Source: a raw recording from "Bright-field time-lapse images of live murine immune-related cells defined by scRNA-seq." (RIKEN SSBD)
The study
The depositors filmed single live mouse cells in bright field, then isolated each with an automated cell picker and profiled it by single-cell RNA sequencing, which gave its type. One set covers three cell lines (T cell, leukemia, hematopoietic progenitor); the other, to which this movie belongs, covers primary peripheral blood mononuclear cells (CD4+ T, CD8+ T and B cells).

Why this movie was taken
It is one of many recordings pairing a live cell's appearance with its sequenced type; it was not chosen for an event. It shows one primary CD4+ T cell. Greyscale transmitted light, Nikon Ti2-E inverted microscope, 20x objective, one focal plane; there is no reporter, and brightness is optical contrast that depends on focus. 30 frames, 1 min apart, 0 to 29 min. The field is a 32 x 32 µm crop, enlarged 4x to 0.08 µm per pixel, with fixed contrast and no frames dropped or averaged. The crop appears re-centred on the cell in each frame (inferred), so travel cannot be read. No treatment is recorded; medium, temperature and substrate are unknown.

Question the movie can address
What do the cell's outline, size, internal texture and optical contrast do over 29 min, if anything?

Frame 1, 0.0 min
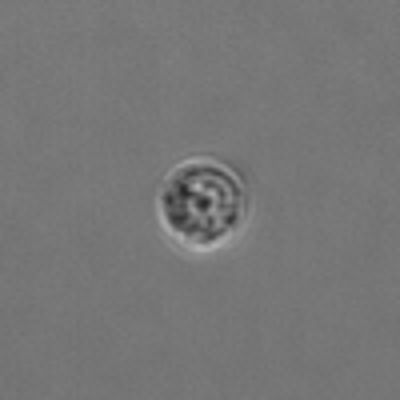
The CD4+ T cell starts out round and unpolarised, about 7 µm across, the size expected of a small, resting mouse lymphocyte rather than an enlarged, activated blast. In such cells a large nucleus packed with condensed chromatin fills most of the volume, leaving a thin shell of cytoplasm with a few mitochondria. A cortex of actin and myosin, linked to the membrane by ERM proteins, holds the cell round and supports short microvilli, while ion pumps and channels set its volume. In resting leukocytes a considerable share of the ERM pool is phosphorylated and membrane-bound; chemoattractants dephosphorylate it transiently at the emerging front, where the membrane can then protrude, and a rear uropod forms (PMC7073024).

Here the outline has no clear protrusion, uropod or bleb. The rim is faint, however, and almost vanishes along part of the margin, so an evenly tensed cortex and an intact membrane are likely rather than shown. The mottled interior likely combines clumped chromatin with organelles, but the concentric arcs and dark central spot are at least partly diffraction from a round cell, so I would not call the spot a nucleolus.

With no stimulus recorded, the next 29 min ask whether the cell stays at rest, polarises, or changes volume or integrity. One still frame cannot show whether it is quiescent, simply unattached, or already stressed.

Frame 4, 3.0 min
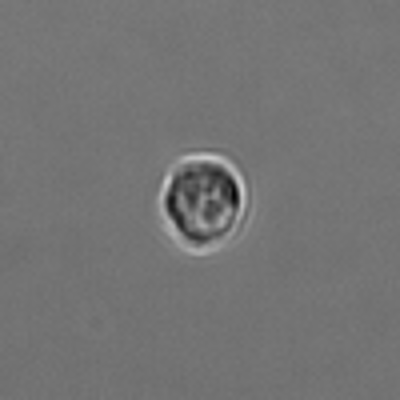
The T cell is not holding a fixed sphere: within a minute its outline goes from round to oval, then blunt-cornered, then slightly egg-shaped, with the long axis changing direction. Such minute-scale fluctuation fits a living cortex in which actin turnover and myosin pulling vary locally. An unattached, slightly non-spherical cell tumbling in the medium would also present a new profile each minute, and these frames cannot separate the two.

The cell has not polarised, since no bulge persists on one side as a leading edge or uropod would. Its projected area is about 10% larger in the 1 min oval than in the frames on either side. A turn or focus shift explains so brief a rise better than swelling, because the size is back by 2 min. The internal pattern is mostly rearranged from frame to frame and the central dark spot is gone by 1 min, as either diffraction or a turn would produce. The stronger edge contrast from 1 min probably reflects a focus shift, so it is not evidence of denser cytoplasm.

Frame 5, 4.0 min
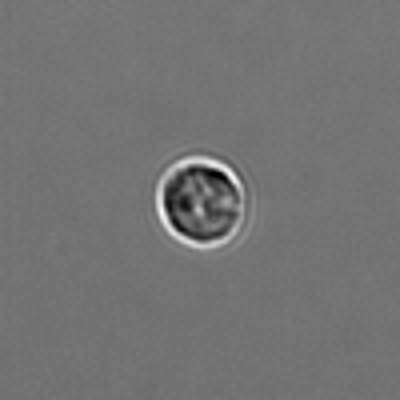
The T cell has taken back the egg-shaped bulge within one minute: the narrow end seen at 3 min is gone and the outline is closer to round, slightly flattened along one flank. A leading edge or uropod would normally be stabilised by polarised actin and myosin signalling, so this quick loss suggests a passing bulge that cortical tension, probably from myosin II, pulled back in. Tumbling could still give the same result by turning the narrow end out of view. The cell's long dimension falls slightly, but its width hardly changes, so this looks like rounding or a new viewing angle rather than volume loss.

Along the flattened flank the bright rim is weaker, and a pale patch and a dark streak reach the edge there. This might be a shallow surface fold or a thinner margin, but a tilted edge in a single focal plane would look alike. The interior is again rearranged, with a new dark spot off-centre that cannot be assigned to an organelle.

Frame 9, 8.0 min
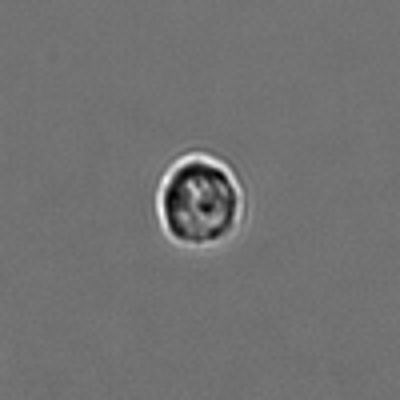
The T cell keeps remodelling its surface without settling on a front or rear. Between 4 and 5 min one flank becomes shallowly indented and the outline turns angular, while the off-centre dark spot and the pale spot beside it stay together and turn by only about 20°. So small a turn does not explain the indentation, which favours real deformation over tumbling for this step, probably from local differences in actin assembly and myosin tension.

The cell is rounder by 6 min. At 7 min it is domed, with a flattened, uneven opposite side; by 8 min the dome has drawn into a blunt point and the flat side is smoother. Much of the internal pattern carries over from 6 to 8 min without turning, so the dome and point are probably real changes of shape; only between 5 and 6 min is the pattern lost, leaving a roll possible there. These two similar profiles might be early polarisation, but neither end has become a clear lamellipodium or uropod. The uneven margin could be small ruffles or a tilted edge out of focus. With its diameter still about 7 µm, the cell shows no obvious swelling, shrinkage or sustained blebbing.

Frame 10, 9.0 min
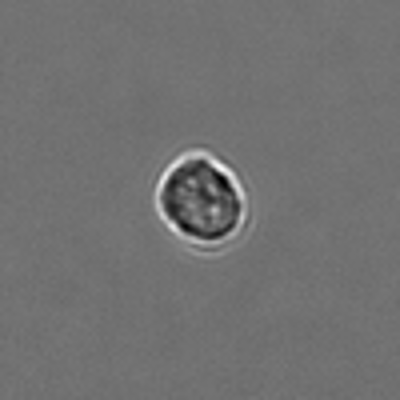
The T cell keeps its blunt point for a second minute and sharpens it, unlike the bulge at 3 min, which was gone a minute later. The flank beside the point has straightened and is slightly hollowed just below the tip, while the opposite side, flat at 8 min, is now rounded and offset, leaving the cell lopsided. Local actin assembly pushing the tip, or myosin tension drawing in the flank next to it, could produce this. It might be the start of polarisation, but the tip has not spread into a lamellipodium or narrowed into a uropod.

The dark central spot has given way to an oblique dark streak and several small pale spots, so the cell has probably turned somewhat or shifted in focus, and part of the new outline may be a changed view. The faint arc outside the rounded side is more likely a diffraction fringe than a thin lamella. The cell's size is nearly unchanged, giving no clear sign of swelling.

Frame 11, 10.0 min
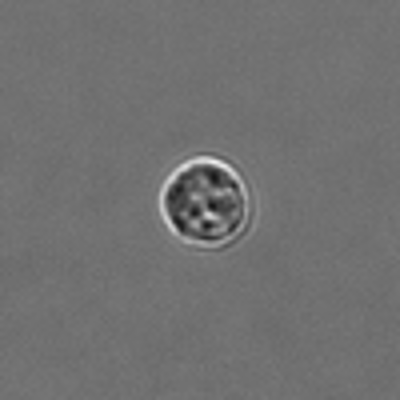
The T cell loses its blunt point within a minute and becomes nearly round, so the lopsided shape at 8 to 9 min did not mature into a front or rear. This weakens my suggestion of early polarisation. The hollowed flank has filled out too, as expected if local actin assembly or myosin pulling eased and cortical tension evened out. Only a slight unevenness remains on the side opposite the former tip. The long dimension shortens by about 0.3 µm while the short one grows by 0.2 to 0.4 µm, which is what rounding up at constant volume would do.

The interior now shows several separate dark and pale spots, and the dark band beneath the membrane is broken into patches. Mouse lymphocyte nuclei contain clumped heterochromatin, which may contribute along with mitochondria, but a focus shift or a turn of the cell could produce this pattern without any change in chromatin. A turn could also have hidden the tip. The rim remains closed and bleb-free, so the coarse texture alone is no sign of apoptosis.

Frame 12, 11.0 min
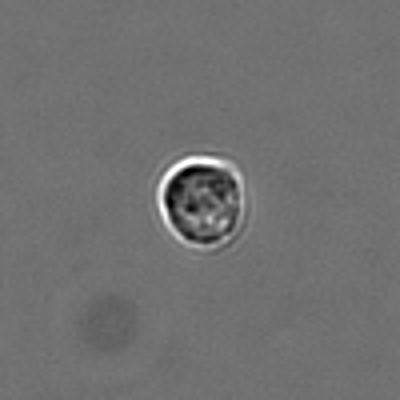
The T cell deforms again after its brief rounding, flattening one flank and raising a low, blunt shoulder where that flank meets the brightest part of the rim. A dark spot in the interior keeps nearly the same place with pale patches on the same side of it, which hints at local reshaping. The rest of the pattern does not match the previous minute, though, so a tilt or partial roll cannot be excluded. Uneven cortical tension from actin turnover and myosin pulling could flatten one side and let the neighbouring margin bulge. The shoulder is not a clear lamellipodium or bleb, and one frame cannot show whether it will last.

The rim and the dark band beneath it are now much stronger opposite the flattened flank. A tilted or slightly refocused surface would do this, so it is not evidence of cortical thickening. The cell's overall size is little changed. The blurred disc away from the cell is out of focus and unidentified, so I would not read it as a neighbouring cell or shed material.

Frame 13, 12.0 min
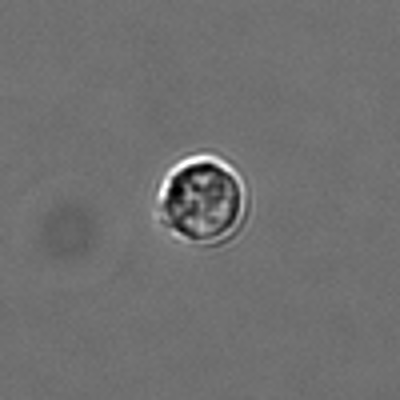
The T cell now has a small, low-contrast projection on one flank, reaching roughly 1 µm past the main body, where a minute ago the margin was smooth. The bright rim is interrupted there, and a pale patch with a dark fleck lies outside the dark band. The weak contrast suggests thin, organelle-poor cytoplasm. Actin assembly could be pushing out a ruffle or small lamellipodium, or pressure could be lifting membrane off a weakened cortex as a bleb. Its irregular edge slightly favours a ruffle, but attached debris or an out-of-focus fold could look similar.

The 11 min shoulder has not persisted; the margin now has a blunt corner between straighter flanks. The interior is rearranged, so a turn may have brought the projection into view. The main body remains about the same size, without obvious swelling. The blurred disc has shifted about 8 µm relative to the cell, but with re-centring this cannot show which moved, so it is not evidence of crawling.

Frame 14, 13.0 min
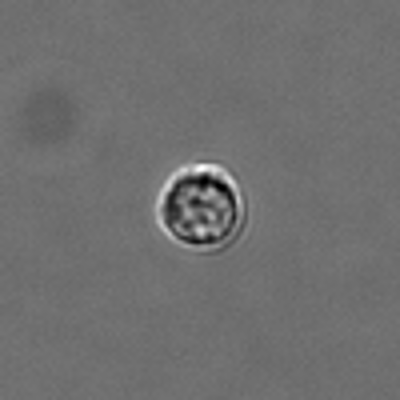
The T cell has lost its small flank projection within a minute, leaving a closed margin with only a blunt corner there, while a broader pale cap has appeared along a neighbouring side. In that cap the bright rim is uneven and about 1 µm wide, and the dark band beneath it is thickened and notched inward. The cell could be retracting one ruffle and starting another as actin assembly shifts around the cortex, with the cap a thin layer of cytoplasm beside the bulky nucleus. A turn of the cell could instead have carried the projection out of view or towards the cap, and tilt or focus can also widen a rim.

The region inside the dark band is slightly smaller, but the outer diameter stays near 7 µm, so I would not read this as shrinkage. The projection's disappearance does not tell a ruffle from a small bleb, since both can retract this fast. The cell still shows no stable front or rear.

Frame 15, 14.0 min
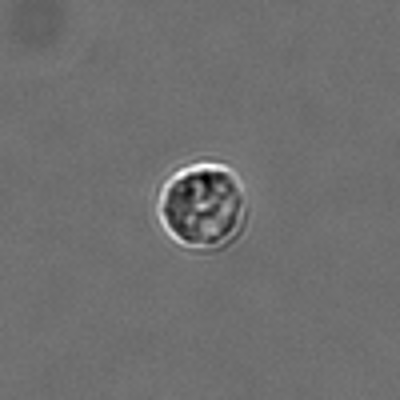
The T cell does not develop the pale cap into a lasting protrusion. Within a minute the rim on that side has narrowed, and textured contents now reach almost to the margin. Actin in a thin ruffle may have disassembled, letting the nucleus and organelles settle back against the cortex. The outer edge there has hardly moved, though, and a fainter outer fringe has appeared around the cell, so a focus shift could explain much of the change and the cap may have been partly optical.

The dark notch beneath the former cap and the pale patch opposite it keep roughly their positions, but the rest of the interior does not match the previous minute, so these two marks are only weak evidence against a turn. The outline is now faceted, with short straight flanks meeting at blunt corners, as uneven cortical tension could produce. The dark band has broken into patches and curved streaks cross the interior, but as at 10 min this need not mean chromatin has reorganised. With its diameter still near 7 µm and its rim unblebbed, the cell shows neither polarity nor clear volume change.

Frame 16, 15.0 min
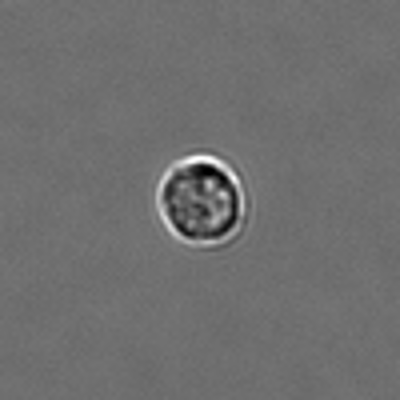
The T cell smooths out the facets of a minute ago and becomes a blunt oval, domed at one end, with a short flattened, faintly dented stretch beside the dome. Cortical tension has probably evened out along most of the margin, while weaker tension or local actin assembly could let the domed end bulge. The cell's longest dimension gains only about 0.1 to 0.2 µm and its width hardly changes, so this is mostly a change of shape or of viewing angle, and no sign of swelling.

The curved streaks inside have given way to finer mottling with small pale spots, and the dark band beneath the membrane is nearly continuous again, thickest under the dome. Such a quick return supports focus or a turn, rather than chromatin reorganisation, as the source of the broken band at 14 min. The closed, bleb-free rim gives no sign of lost integrity, and one minute of bulging does not establish a front.

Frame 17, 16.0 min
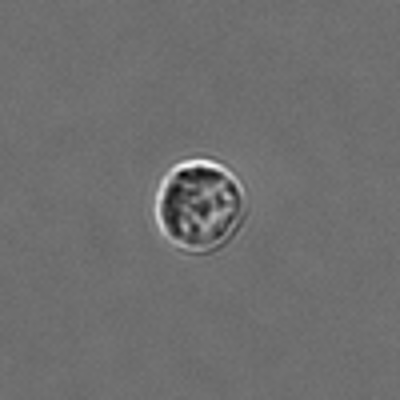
The T cell gives up its domed end within a minute and becomes broadly rounded on that side, while a neighbouring flank straightens and meets the rest of the margin at a blunt corner. The dome therefore did not mature into a leading edge; more likely cortical tension drew it in while actin turnover or myosin pulling reshaped another stretch. The central dark spot, a pale spot near the new corner and a few paler patches keep roughly similar positions, so real deformation is plausible, though a modest tilt could contribute.

The bright rim fades at the corner, which could mean a slightly thinner margin or a tilted edge, and nothing extends beyond it as a ruffle would. The dark band is again broken and pale streaks branch across the interior. This pattern comes and goes within minutes, so it does not show progressive chromatin condensation. Length and width barely change, so there is still no sign of volume change.

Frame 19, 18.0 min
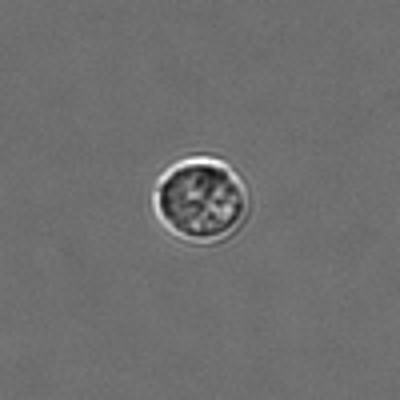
The T cell's margin swells into a broad, blunt bulge at 17 min and is smooth again by 18 min, so this protrusion does not become a lasting front either. The flank that was straight at 16 min bows outward beside the former corner, with a shallow notch where it meets the rest of the margin. Dark, textured contents reach almost to its edge, unlike a clear bleb or thin lamellipodium, so a locally weakened cortex probably let cytoplasm and organelles move outward together. The bright rim nearly vanishes there. That side has had the faintest rim in most frames, whatever the cell's shape, so the missing rim is probably optical and may exaggerate the bulge.

By 18 min the cell is a smoother oval, its long axis roughly perpendicular to the slight elongation at 16 min; a small step remains near the notch. A cluster of pale spots stays on the former bulge's side, weakly favouring cortical recoil over a large roll for this step. One dimension grows as the other shrinks, with no clear volume change. The tiny rim gap opposite the step could be a fold or an optical break, and is no evidence of membrane rupture.

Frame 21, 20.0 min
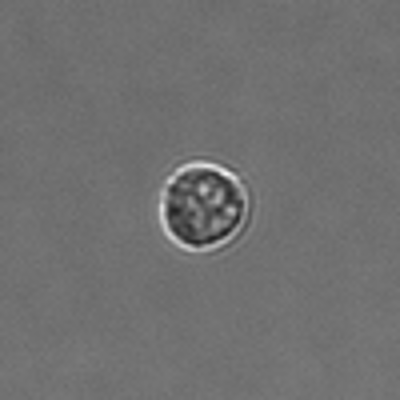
The T cell rounds up from its 18 min oval, and is close to circular by 20 min. Its long axis shortens by about 0.4 µm while the perpendicular one grows by about as much, as expected if cortical tension, probably maintained by myosin II, evens out around a constant volume. A new viewing angle remains possible, but water loss would not widen the cell. By 20 min one flank is slightly straightened and ends in a blunt corner, but no front or rear has formed.

A small break or step in the rim stays on roughly the same flank at 18, 19 and 20 min, drifting by some 15°, and pale material recurs on the opposite side. This makes a shallow surface fold on a slowly turning cell somewhat more plausible than a chance optical break, although the other internal spots cannot be followed and a larger roll is not excluded. At 19 min the rim fades and doubles on one side, then closes evenly a minute later. Tilt or focus would explain that brief change without membrane damage.

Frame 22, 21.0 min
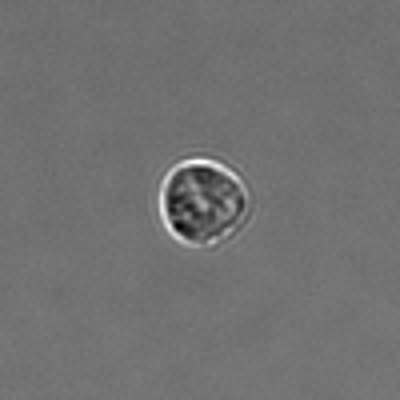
The T cell flattens one flank further and draws the neighbouring margin into a blunt corner, extending the slight straightening seen at 20 min. Its opposite side stays broadly rounded. Locally higher myosin tension could pull the flank in and leave the corner standing out. Along the flattened stretch the bright rim breaks into short segments, with a shallow step at one end. Membrane gathered into small folds or ruffles over a contracting cortex would do this, but a tilted edge would look much the same, and nothing projects clearly beyond the margin.

The rim break seen from 18 to 20 min has now closed into a smooth arc, so any fold there was short-lived or has turned out of view. A pale patch near the corner stays roughly in place, favouring local deformation, but most of the interior is rearranged and a modest turn remains possible. The diameter is still about 7 µm, so neither swelling nor shrinkage is evident, and one frame of a corner does not establish polarity.

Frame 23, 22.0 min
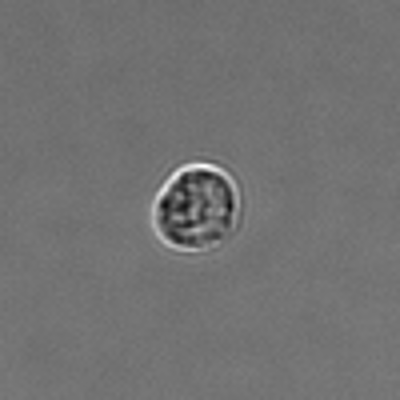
The T cell shifts its flattening to the opposite side within a minute. The corner of 21 min rounds off, and a formerly curved flank becomes straight, even faintly hollowed, ending in a blunt shoulder. Myosin tension may have eased on one side and risen on the other, so this corner did not become a front or rear either.

The stretch of broken rim stays on roughly the same flank while the straight side changes. That flank has carried the faintest rim in most frames since the start, and other cells filmed this way also keep one weak side while they turn, so it is not a landmark that rules out rotation. Its short bright segments have given way to a wider gap where pale, low-contrast material meets the margin. This could be a thin ruffle or fold, but a tilted edge or uneven optics would look similar. With the diameter still about 7 µm and no visible spill or loss of internal contrast, the gap is not evidence of rupture. The new pale arc inside cannot be assigned to an organelle, and the rearranged interior leaves a roll possible.

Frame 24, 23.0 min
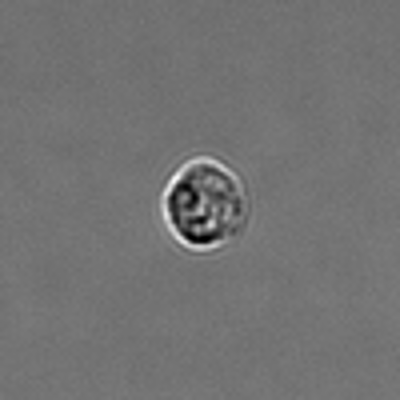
The T cell reshapes into a blunt-ended egg: the dome beside the 22 min straight flank narrows as its other side flattens too, and the lower shoulder rounds off. The long axis swings by about 45° while the internal pattern turns by only a few degrees, so the cell has deformed around its contents rather than rolled. This is among the clearest signs in the recording of an active cortex; myosin tension along both flanks could squeeze the contents toward the blunt end and the opposite pole. The longest dimension stays near 7 µm, so there is no sign of swelling.

The weak stretch of rim now spreads over about a quarter of the margin, with pale, low-contrast contents beside it. A thinning edge or flattened ruffle there is possible. However, this side has usually been the fainter one, and the rim and dark band are stronger opposite, so tilt or uneven optics is at least as likely, and nothing visibly spills out. A pale spot bordered by a dark ring sits where a pale and dark pair lay at 22 min, as part of the retained pattern. It could be an organelle or diffraction, and need not be a vacuole.

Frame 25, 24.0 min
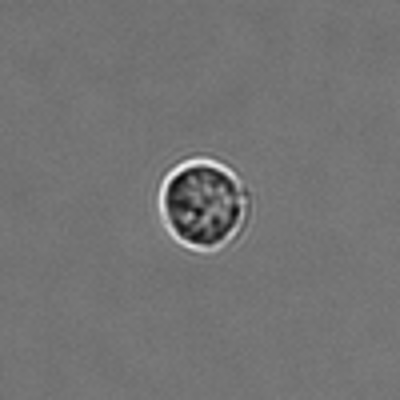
The T cell blunts its egg shape into a slightly rounder outline and shows a small projection on its usually faint flank. A pale knob with a dark fleck reaches roughly 0.5 to 1 µm past the margin, and the rim is interrupted only at its base. A patch of actin assembly could be pushing out a microvillus cluster or ruffle, or membrane could be lifting off the cortex as a small bleb. Attached debris would look similar, much as with the 12 min projection.

The rest of that flank has regained a bright rim and dark band, so the broad weakness at 23 min was probably mostly tilt or focus, not a thinning edge. The ringed pale spot is gone and finer mottling fills the interior, making a turn or focus shift likely and a stable vacuole unlikely. A blunt corner remains at one pole, with size little changed and no established polarity.

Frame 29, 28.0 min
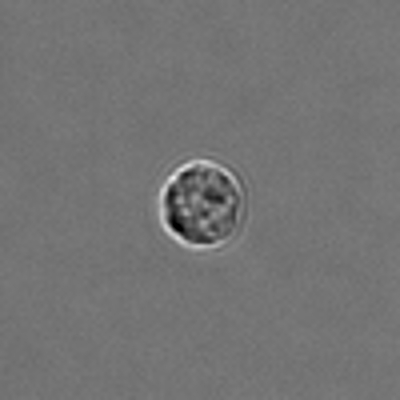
The T cell takes back its small projection by 25 min, then keeps reshaping without building a front, ending nearly round at 28 min. The projection's short life fits a ruffle or small bleb retracting, although a turn could have hidden it or attached debris could have come off. At 26 min the same flank is faint and notched. By 27 min one pole is flattened and broad while the other tapers, and a small dark fleck stands just outside the margin close to where the 24 min knob was, again gone a minute later. The membrane there may have protruded twice, but debris coming in and out of view fits too. Shifting actin assembly and myosin tension would produce such short-lived forms.

A dark patch beneath the membrane, opposite the faint flank, shifts by a few tens of degrees from 26 to 28 min while the rest of the interior is rearranged. Because the band is usually darker on that side, the patch is a poor landmark, and these minutes cannot separate deformation from a roll. The elongated pale patch at 27 min is gone by 28 min, giving no support for a stable vacuole. With the diameter still about 7 µm and no sustained blebbing, swelling, shrinkage or rupture is not evident.

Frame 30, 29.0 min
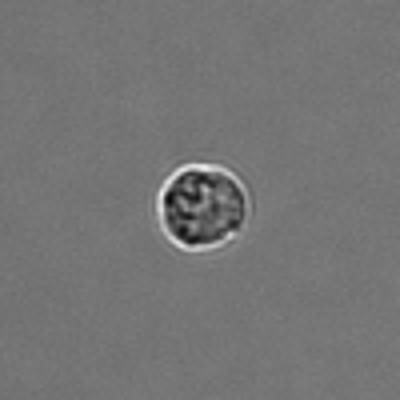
The T cell ends the recording nearly round, with one small notch where a bright spot sits in the rim and the dark band beneath is drawn inward. Myosin pulling on a patch of cortex could pucker the membrane into a shallow fold there, although a turn may have brought an existing fold into view. Nothing extends beyond the margin as a ruffle or bleb.

One dimension is about 0.5 µm larger and the other 0.1 to 0.4 µm smaller. The formerly faint rim on the longer axis is now thicker and brighter, so reshaping or focus explains this better than swelling. The dark patch beneath the membrane is smaller and broken up, and curved dark bands replace the mottling, which leaves a partial turn possible.

Over 29 min the cell keeps its roughly 7 µm size and closed margin while forms come and go within minutes. That fits a living, unpolarised small lymphocyte with an active cortex, but tumbling and focus shifts prevent certainty, and shape alone cannot establish quiescence.

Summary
A small resting lymphocyte is mostly nucleus, held in shape by an actin-myosin cortex linked to the membrane, with volume set by ion transport. Local actin assembly or uneven myosin tension can deform it, and lasting polarity normally needs one side stabilised as a front and another as a rear.

This CD4+ T cell begins round, about 7 µm across, and changes outline within minutes. It forms an egg-shaped bulge at 3 min, a blunt point at 8 to 9 min and a broad bulge at 17 min, and loses each within about a minute or two. Small projections at 12 and 24 min are gone in the next frame, and a fleck stands outside the margin again at 27 min. Between these episodes it rounds up, as at 10, 20 and 28 min, with one axis often lengthening as the other shortens, probably through cortical tension. It ends nearly round with a small notch at 29 min. No leading edge or uropod becomes established. Another T cell of the same dataset, a CD8+ cell, shows elongated shapes with a narrow tail under similar imaging, so such polarity would have been visible here. An active cortex fits best, though tumbling probably contributes to some of the shapes.

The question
The movie answers this partly. Outline is the clearest part: the cell alternates between round, faceted, oval and cornered forms, seen by comparing 0, 10, 15, 21 and 29 min. Mean diameter, measured along the bright rim, stays between about 6.6 and 6.9 µm apart from 7.2 µm at 1 min, while the longest dimension ranges over about 0.9 µm. Size is a few percent smaller late than early, mostly because of the first frames, and rises again at 29 min; this is small enough for focus to explain, and true volume cannot be measured from one plane. Internal texture shifts between fine mottling and coarse spots without direction, so it shows no progressive chromatin condensation. Contrast is weakest at 0 min. The rim is faintest on the same side in most frames, and other cells filmed this way also keep one weak side while they turn, so this is probably uneven optics rather than a property of the cell. Sustained blebbing or rupture is not evident. Crawling cannot be judged.

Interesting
1. The cell's protrusions rarely outlast two minutes. It might be sampling its surroundings without a stabilising signal, or turning different profiles into view. I am fairly confident that some deformation is real: from 4 to 5, 6 to 8 and 22 to 23 min the internal pattern is retained with little turn while the outline changes. In most other steps the pattern is no more alike than in distant frames, so rolling or refocusing cannot be excluded. Faster three-dimensional imaging with a membrane dye and an F-actin reporter, with and without actin or myosin II inhibitors, would test this.

2. The usually faint flank shows a projection at 24 min, a notch at 26 min, a fleck outside it at 27 min and another notch at 29 min. A recurring fold or weakly polarised cortex is possible. Confidence is low, because the faint rim there is probably optical, the cell may turn between frames, and attached debris could look the same. Imaging membrane with ERM proteins, using an internal landmark to track orientation, would distinguish them.

3. The interior is repeatedly rearranged within a minute while size barely changes. The nucleus may rotate or deform, or the whole cell may turn, but confidence is low because focus alters the same pattern. Z-stacks with low-dose DNA and mitochondrial dyes would show whether chromatin or organelles move.

